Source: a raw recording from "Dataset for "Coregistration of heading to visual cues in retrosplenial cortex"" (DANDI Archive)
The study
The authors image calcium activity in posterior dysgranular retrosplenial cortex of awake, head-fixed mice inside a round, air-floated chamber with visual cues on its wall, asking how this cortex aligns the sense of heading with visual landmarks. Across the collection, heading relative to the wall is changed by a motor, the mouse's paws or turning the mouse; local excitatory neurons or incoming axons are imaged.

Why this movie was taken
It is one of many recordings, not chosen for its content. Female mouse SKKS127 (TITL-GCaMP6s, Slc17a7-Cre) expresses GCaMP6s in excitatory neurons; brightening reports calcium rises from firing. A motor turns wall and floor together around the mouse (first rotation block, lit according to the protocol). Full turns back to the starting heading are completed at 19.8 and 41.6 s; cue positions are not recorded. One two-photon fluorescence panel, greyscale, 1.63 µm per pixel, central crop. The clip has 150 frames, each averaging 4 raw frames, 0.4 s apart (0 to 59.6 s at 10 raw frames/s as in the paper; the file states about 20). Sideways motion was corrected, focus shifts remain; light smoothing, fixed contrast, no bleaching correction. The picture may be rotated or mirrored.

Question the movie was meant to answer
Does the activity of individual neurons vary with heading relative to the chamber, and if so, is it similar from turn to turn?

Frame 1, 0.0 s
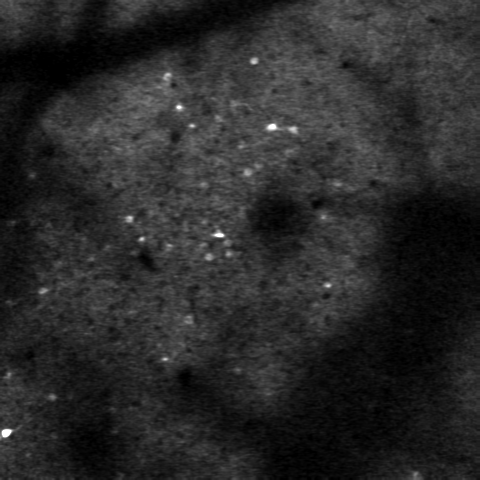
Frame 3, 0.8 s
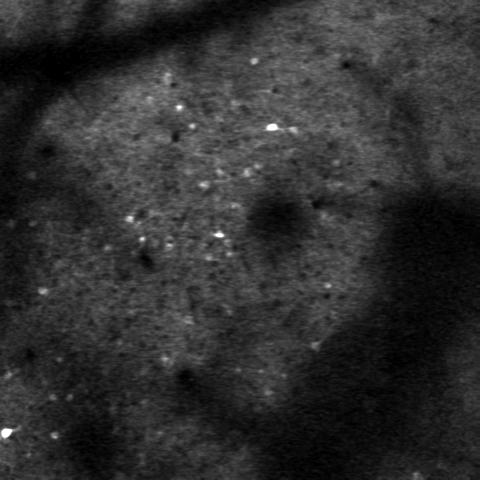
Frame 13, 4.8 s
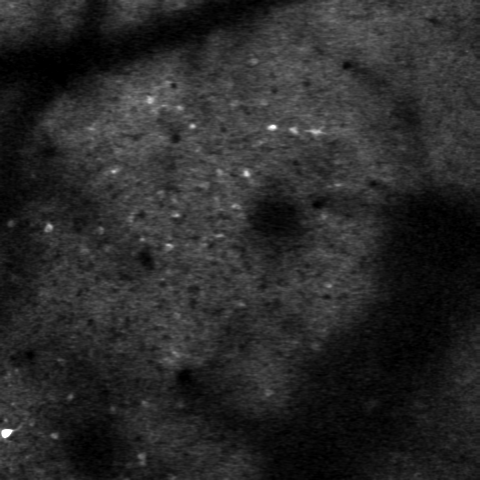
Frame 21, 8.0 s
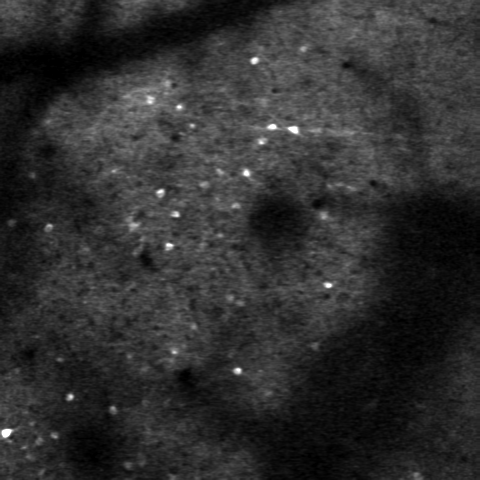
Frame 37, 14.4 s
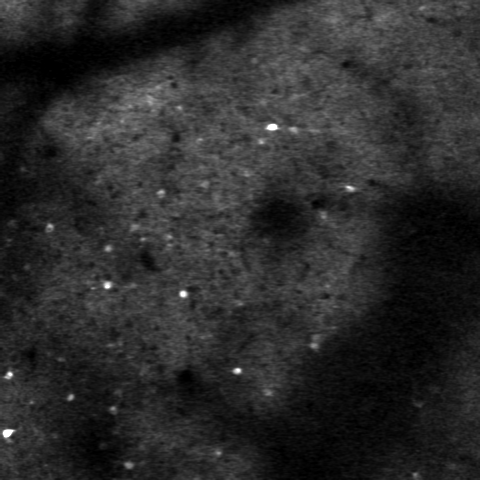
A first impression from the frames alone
The same four distant neurons become visible together at least three times, at different headings. Seen: at 8.0 s the four bodies are bright together at fixed positions. At 34.0 s the same four positions are lit again. At 56.0-57.6 s they are lit again, with the row neighbour joining last. All four are also discernible at 0.0 s, two of them faintly. Between these times (about 14-22 s, 46.8 s and 52-54 s) most are dim or absent, and at 27.2 s only two are bright. The turn phases differ (about 40%, 65% and 80-88%), so heading does not explain the joint return. Inference: this could be a recurring co-active ensemble driven by internal state, or by a variable other than heading such as movement, arousal or turning speed. Main rival: all four lie in one thin plane that comes into focus at those times. The long-bright neuron is reduced at 34.0 s and 56-59.6 s, as either idea could predict. The notes compared each cell with heading, or the whole set at two times, but did not follow this group.

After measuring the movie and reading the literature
Four scattered neurons brighten together at different headings
In one minute of one movie, four separated neurons in a mouse's retrosplenial cortex brightened together three or four times while the mouse faced different directions, but with 126 active cells to choose from, foursomes this tight are expected by chance, so a special group is not shown.

First, what came out against an ensemble. I split the clip in two and counted foursomes among 126 active bodies at least as correlated as this one in both parts. There were 3, against a mean of 5.7 after permuting cell identities (P = 0.50); at another split 84 against 123 (P = 0.58). Foursomes like this are expected from selection alone. Depth control, a movement record and the same cells in another block could not be had.

What is seen. Four of four named bodies, 132-386 µm apart, rise together at about 0-2, 5.5-10, 34-35 and 57-60 s and are almost absent near 22 and 53 s. At a stricter threshold the 34 s event is lost, because the edge cell is weak there. The upper-left cell and the cell below also brighten without the group. One mouse, one minute, one field: nothing wider is claimed.

Heading. The events fall at 73°, 219°, 311° and about 0-28°, and two returns to 205-213° pass without the group. Heading does not explain the joint return.

Focus and processing. The clip is a single plane, four raw frames averaged, sideways shifts corrected, cut to the first 60 s of a longer recording. Averaging over 0.4 s cannot create multi-second joint rises in distant cells; axial motion could contribute. The masked tissue texture does change slowly, but the three event times do not share a texture (0.81-0.82), and 34 s looks more like 22 s, when all four are dark (0.86). Yet texture and background regression lowers the group's mean correlation from 0.57 to 0.36, removes most of the movie's weak pair carry-over, and texture changed more than usual at the 55 s onset. A single returning plane is disfavoured; a partial contribution is not excluded. The short excerpt leaves few independent events, which favours coincidence.

For a real subgroup. Using only the first 25 s, the other three cells rank 1, 2 and 4 among the edge cell's partners and stay correlated later (0.18-0.71). But the reader picked them with the later events in view.

Literature. The source paper treats heading; I found no such group in the parts read. Returning ensembles are known in visual cortex (PMC8376248), and running modulates retrosplenial cells (PMC7438634).

Verdict. The observation is right. Independence from heading is supported for these events. A recurring ensemble driven by internal state or movement is not shown (about 25%); its cause is untested.

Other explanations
1. Genuine recurring co-active subgroup driven by movement, arousal or another non-heading variable, about 25%. For: heading explains 11-19% of each trace and leaves mean r 0.58; partner ranks. Against: foursomes this tight in both parts are no more numerous than after identity permutation; turning speed correlates only 0.04-0.24; no pupil or locomotion record for this clip.

2. Focus or slow tissue change as the main cause, about 10%. For: slow plane change is real (texture PCs agree between interleaved spatial strips, 0.94-0.99); four texture PCs plus background explain 45-83% of each trace and cut mean r to 0.36, although slow regressors fit slow traces easily; the movie's weak pair carry-over (0.085) drops to 0.002 after texture regression at the 25.2 s split, 0.024 (P = 0.04) at 30 s; the long-bright neuron dims at 34 and 56-60 s; texture change at 55.2 s is at the 88th percentile. Against: the three times do not share a texture (8 vs 34 s 0.81, 8 vs 57.6 s 0.82, 34 vs 57.6 s 0.82), while 34 s matches the dark time 22 s better (0.86); at the 5.2 s onset texture change is unusually small (11th percentile). No z-stack, and my texture measure was not calibrated against a known depth shift.

3. Heading tuning, under 3%: absent at repeats of 205-213°.

4. Internal compass drifting relative to the wall, about 2%: intervals irregular; the other bodies are in different states at the events.

5. Sideways shift, repeated frames, neuropil bleed: rejected.

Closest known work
Nearest: PMC8376248 (opened in passages), ensembles of scattered excitatory cells in mouse layer 2/3 visual cortex, in spontaneous and evoked activity, defined by co-activity beyond circular shifts and stable for weeks. Same: groups that return. Differs: visual cortex, systematic detection over sessions. Left as new: only that four retrosplenial cells did this at different headings in one minute of forced rotation, without evidence beyond selection.

PMC7438634 (opened in passages): some retrosplenial CaMKII neurons correlate with run speed, even in darkness; a possible shared driver, no recurring group.

PMC5557927 (opened in passages): location-linked retrosplenial sequences; place-locked, unlike this.

PMC7318612 (opened in passages): axial shifts of microns change intensity of small structures, less so somata about 10 µm across; a methodological rival.

PMC10082791 (source, opened): heading tuning only.

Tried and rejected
A check failed on import. A check used wrong coordinates (sheet title offset) and is discarded except its duplicate-frame check.

Whole-population recurrence at the event times: not found, similarity -0.26 to 0.11; two of six time pairs (0.4/34.8 and 34.8/58 s) are at the 89-90th percentile for their lag. Turning speed: weak.

Random-quartet and single-group shift tests and the few-bodies-pass test (3 found, 0.18 expected) ignore that cells and times were chosen by eye.

The texture-regressed foursome excess (2307 against 0.3) is not used: shared regressors leave shared residuals that shifting destroys. Under identity permutation it vanishes. The sampled quartet fractions in a check rest on 0 and 2 hits and are replaced by exact counts in a check.

Foursome counts overlap in membership, so they are not independent groups.

